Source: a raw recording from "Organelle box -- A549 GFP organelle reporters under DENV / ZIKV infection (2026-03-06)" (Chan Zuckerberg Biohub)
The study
Live A549 human lung adenocarcinoma cells, each well carrying one GFP-tagged organelle marker, are imaged in 3D every 6 hours in uninfected, Dengue-infected and Zika-infected wells.

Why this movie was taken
It is one of 8 Zika fields (well D1) with the MAP4 marker, collected alongside Dengue fields (well C1) and uninfected fields (wells A1, B1) for comparison. Nobody chose it for what it shows. Left panel: GFP-tagged MAP4, a microtubule marker, as a maximum projection that may not span the cells' whole depth, shown with gamma 0.7 and fixed contrast; the brightest parts can saturate. Right panel: label-free phase of the same field, one plane, reconstructed from brightfield. Spinning-disk confocal, 0.353 µm per pixel. There are only 4 frames, at 0, 6, 12 and 18 h after the first; filming began a few hours after virus was added, and the dose is not given. No channel reports which cells are infected. Cells can move, divide or detach unseen between frames. No correction for bleaching, drift or focus was added.

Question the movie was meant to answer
In a well given Zika virus, do the MAP4-labelled microtubules, cell shape or cell number change over 18 h, and if so, how and in which cells?

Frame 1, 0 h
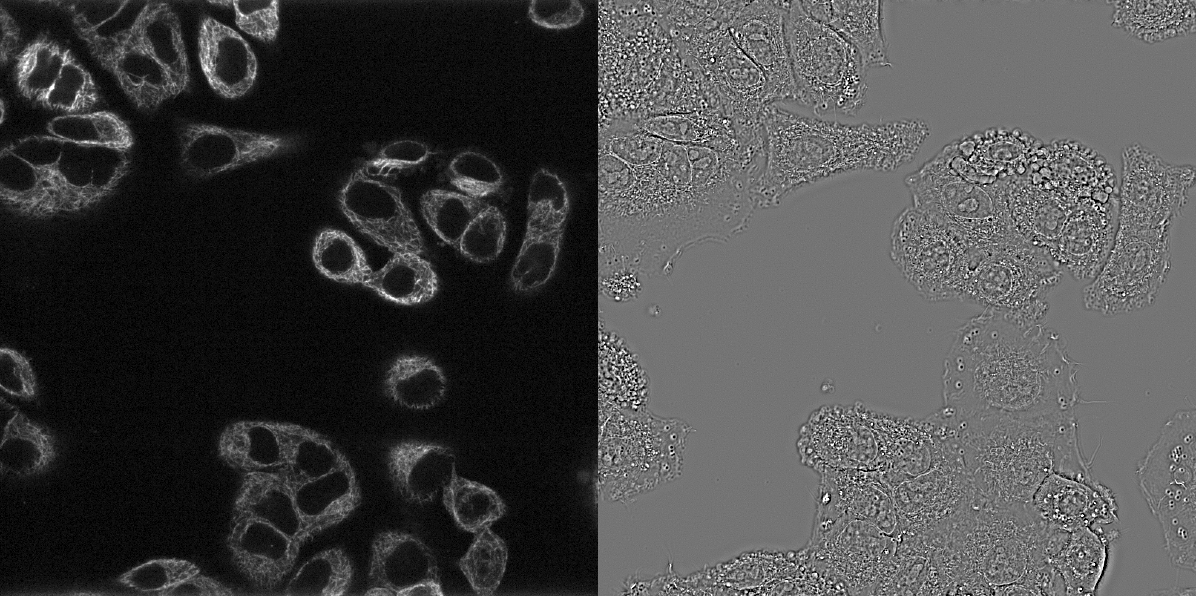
These A549 lung carcinoma cells are in interphase, with their microtubules forming intact networks around the nuclei. MAP4 binds along the microtubule wall and stabilises it, so GFP-MAP4 shows the polymer that positions organelles, carries ER and vesicle traffic, and is rebuilt into a spindle at mitosis. Fine filaments fill the cytoplasm and skirt dark, MAP4-free nuclei, and no spindle is evident. In a tapered cell beside the upper-left group they converge into its pointed extension, as expected of a polarised cell. A larger neighbour has several nuclear profiles or lobes separated by MAP4 strands. In the central island two bright cells are joined by a narrow MAP4-filled neck, so they may be sisters from a recent division.

The cells sit in islands with open substrate between them. Phase shows broad, thin margins reaching well past the MAP4 signal, notably in the flat cell between the two central groups; the projection probably misses this shallow cytoplasm, so a compact MAP4 ring need not mean a retracted cell.

Zika replicates on ER membranes. In A549 cells it is known to draw its replication vesicles to one side of the nucleus inside a microtubule cage (PMC13288479), and in other cells it can swell the ER into vacuoles before death (PMC6971992). Cells at the top of the central island carry coarse round bodies along their margins, probably surface blebs. Uninfected wells hold the same bubbly-edged cells, so these bodies are no sign of virus.

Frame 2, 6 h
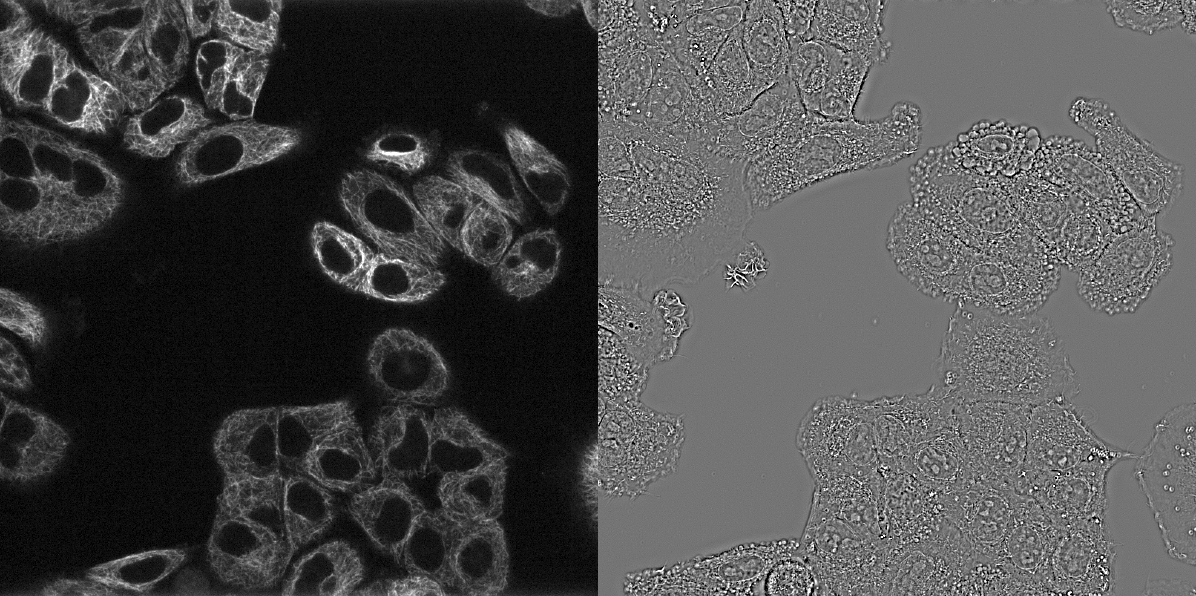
The cells stay attached, spread and rearrange their microtubules rather than losing them, and one has entered division, so no MAP4 change yet points to Zika. At the lower margin of the lower island a cell has rounded into a ball in phase, with diffuse MAP4 and no dark nucleus. Mitotic cells look like this in uninfected wells too, as the interphase network is taken apart, although no spindle is resolved here.

Elsewhere fine filaments still reach toward the cell edges, with no consistent one-sided perinuclear cage. The lower island shows more MAP4-filled cells, but phase shows it was already mostly occupied; a lower imaging plane, along with spreading, probably explains this, since MAP4 fills more of the cells over the same interval in uninfected fields. Two compact cells at its right edge have flattened.

Beside the central island, an elongated unit has resolved into two cells, the upper now reaching the island, as motile A549 cells can do without infection. The large cell by the left edge now shows four separate nuclear profiles, favouring multinucleation over lobing. A neighbour at that edge pushes a ruffled front toward the open ground.

The coarse bodies have diminished in one cell at the top of the central island. Its neighbour keeps a bright, compact MAP4 ring and a bubbly margin, probably blebbing, which uninfected cells show as well.

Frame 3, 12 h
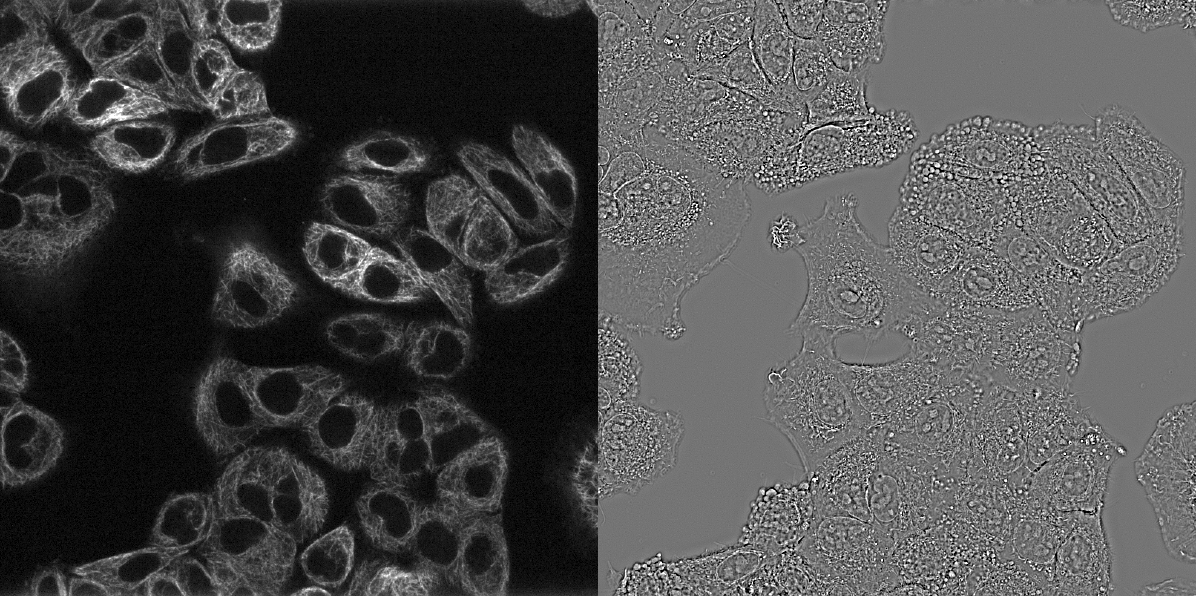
The cells are closing the gaps between islands by spreading, migrating and probably dividing, all with filamentous microtubule networks, so there is still no sign of collapse by 12 h. Cell cover has risen from about 64% to 73% of the field, a pace matched in uninfected wells. A flat cell now occupies formerly open ground between the islands, its MAP4 denser toward a protrusion. Its origin is unclear; it may be the cell with a ruffled front that has left the left-edge group, or may have crawled from an island. Where one flat cell bridged the islands, two smaller cells sit side by side, perhaps daughters of an unseen division, though neighbours could have moved in. The rounded cell of the lower island is gone and small spread cells occupy its place, so it probably completed division.

The bubbly-margined cell atop the central island has flattened and its MAP4 ring has widened, but round bodies still line its edge. It has survived without losing the blebs. The tapered cell has shortened its point and gained a beaded margin, and a cell at the edge of the lower island is now beaded too.

Two cells of the upper-left group hold dense MAP4 beside indented nuclei, and a few in the lower island and at the left edge have MAP4 pushing into the nuclear outline. This resembles the cage known in Zika-infected A549 cells (PMC13288479), but indented nuclei also occur in uninfected wells and most cells here lack a rounded mass, so the cause stays open.

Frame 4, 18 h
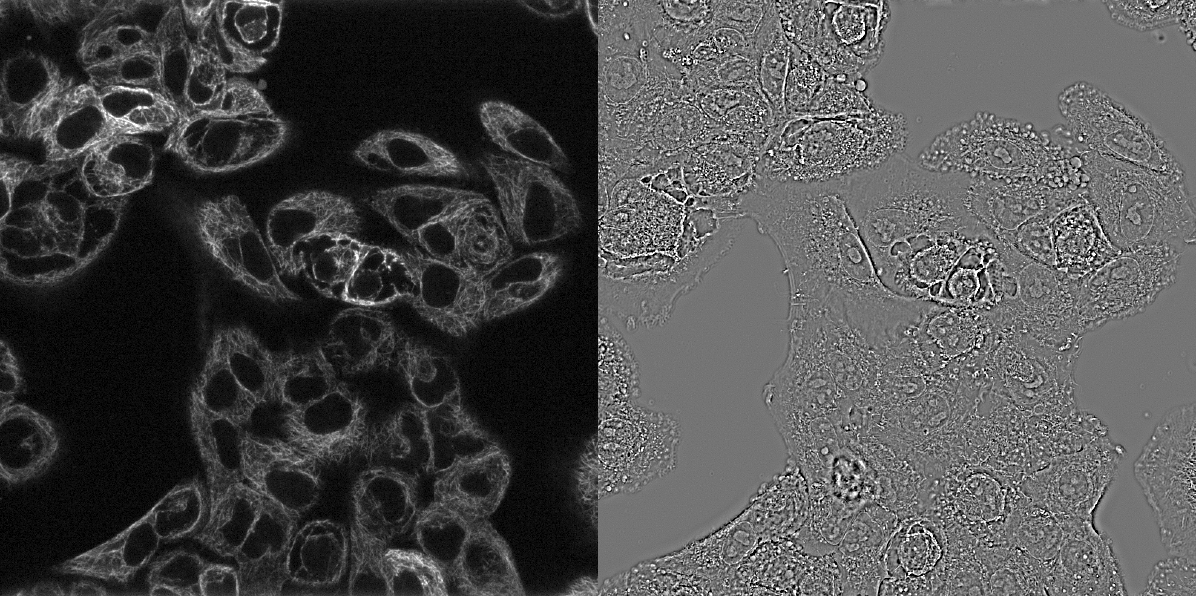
Many cells now reorganise their microtubules in a way that fits Zika, the first strong sign in this field. In two adjoining cells of the central island, large MAP4-free compartments push the polymer into thick partitions, and phase outlines the same spaces, so these are probably vacuoles rather than lost signal. The multinucleated cell by the left edge has gone from a spread meshwork to a central tangle inside a thin rim, with clear spaces between. The formerly tapered cell has also opened MAP4-free spaces around its nucleus, crossed by thin strands. One cell atop the upper-left group and one low in the lower island carry a MAP4 ring inside another, with a clear gap between, and a central-island cell has wound its microtubules into a whorl beside its nucleus.

Rounded or curled MAP4 masses now press into nuclei in roughly ten cells across the islands. In A549 cells Zika gathers its replication vesicles beside the nucleus within a microtubule cage (PMC13288479), and in other cells it can swell ER into vacuoles (PMC6971992); both would fit. Three uninfected fields at this time keep fine meshworks, with some indented nuclei but no such clefts or nested rings, whereas two other fields of this Zika well have them. Infection in any one cell remains unproven without a marker.

Neighbours with fine networks show the response is patchy. The flat cell has elongated against the central island and the gap to the lower island has closed, so spreading continues. One compact granular body on the lower island, with no clear MAP4 of its own, may be a dying cell or debris; widespread cell loss is not evident.

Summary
A549 cells use microtubules to hold their shape, position organelles and polarise for movement, and GFP-MAP4 marks that polymer. Zika replicates on ER membranes, and in A549 cells it is known to gather replication vesicles beside the nucleus within a microtubule cage (PMC13288479). At 0 h the cells formed separate islands, with filamentous networks around MAP4-free nuclei. From 6 to 12 h they spread, crawled and rearranged their neighbours; one had rounded, probably for mitosis, at 6 h and was replaced by spread cells by 12 h. A flat cell occupied the gap between islands by 12 h, and the islands had largely joined by 18 h. A bubbly-margined cell in the central island flattened but kept its bubbles to the end, so it survived; uninfected wells hold similar cells. Nuclear indentation beside dense MAP4 appeared in some cells at 6 to 12 h. At 18 h a subset had changed sharply: two adjoining central cells held large MAP4-free compartments, probably vacuoles; the multinucleated cell had a central tangle inside a thin rim; the once-tapered cell had clear spaces around its nucleus; and cells in every island had a MAP4 ring, whorl or curled mass around or against the nucleus. Many neighbours kept fine networks.

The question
Partly. Microtubules change in a subset of cells, clearly only at 18 h, when MAP4 is displaced by probable vacuoles or gathered near nuclei. The 12 h frame shows possible forerunners, but indented nuclei also occur without virus. Shape changes at every interval, and cell cover rises from about 59% to 77% of the field; three uninfected fields gained about 19 to 23 points, so spreading and gap closure are not effects of Zika. More MAP4-filled profiles appear over time, yet focus, spreading, migration and cells crossing the field edge prevent a firm count; widespread loss is not seen, and one granular body at 18 h may be a dying cell. The late changes fit Zika: strong phase contrast from clefts and granules rose between 12 and 18 h here and in two other fields of this well, and fell in three uninfected fields, which showed no similar clefts or nested rings. With one Zika well compared, and no infection marker, this links the change to the well rather than proving infection in any cell. Nor does it separate Zika from Dengue, whose fields were not compared.

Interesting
1. The two vacuolated cells were adjoining, brightly MAP4-labelled neighbours throughout, were joined by a narrow neck at 0 h, and one had an indented nucleus at 12 h. They may be sisters sharing a fate, infected together, or sensitised by high GFP-MAP4. In another Zika field the clefts also appeared in a brightly labelled cluster, but bright cells in uninfected wells stayed intact, so brightness alone is not enough. The pairing is fairly sure, its cause unknown. Track lineages and stain for viral envelope or double-stranded RNA, comparing MAP4 intensity with vacuolation.

2. At 18 h, a cell at the top of the upper-left group and one at the bottom of the lower island show a MAP4 ring around or beside the nucleus, separated from the outer network by a clear gap; phase outlines similar rings. ER swelling could clear this zone, or it could be a replication cage, entosis (one cell inside another) or stress. Confidence is moderate for the structure, low for its cause. Use full-depth imaging with ER, membrane and viral markers.

3. The multinucleated cell changed strongly while many mononucleate neighbours did not. Multinucleated cells in uninfected fields kept a fine meshwork at the same time, so multinucleation alone does not cause the change. Its large cytoplasm may favour infection or stress, but one cell is only a hint. Score vacuolation by nuclear number in Zika and uninfected wells, with faster imaging.

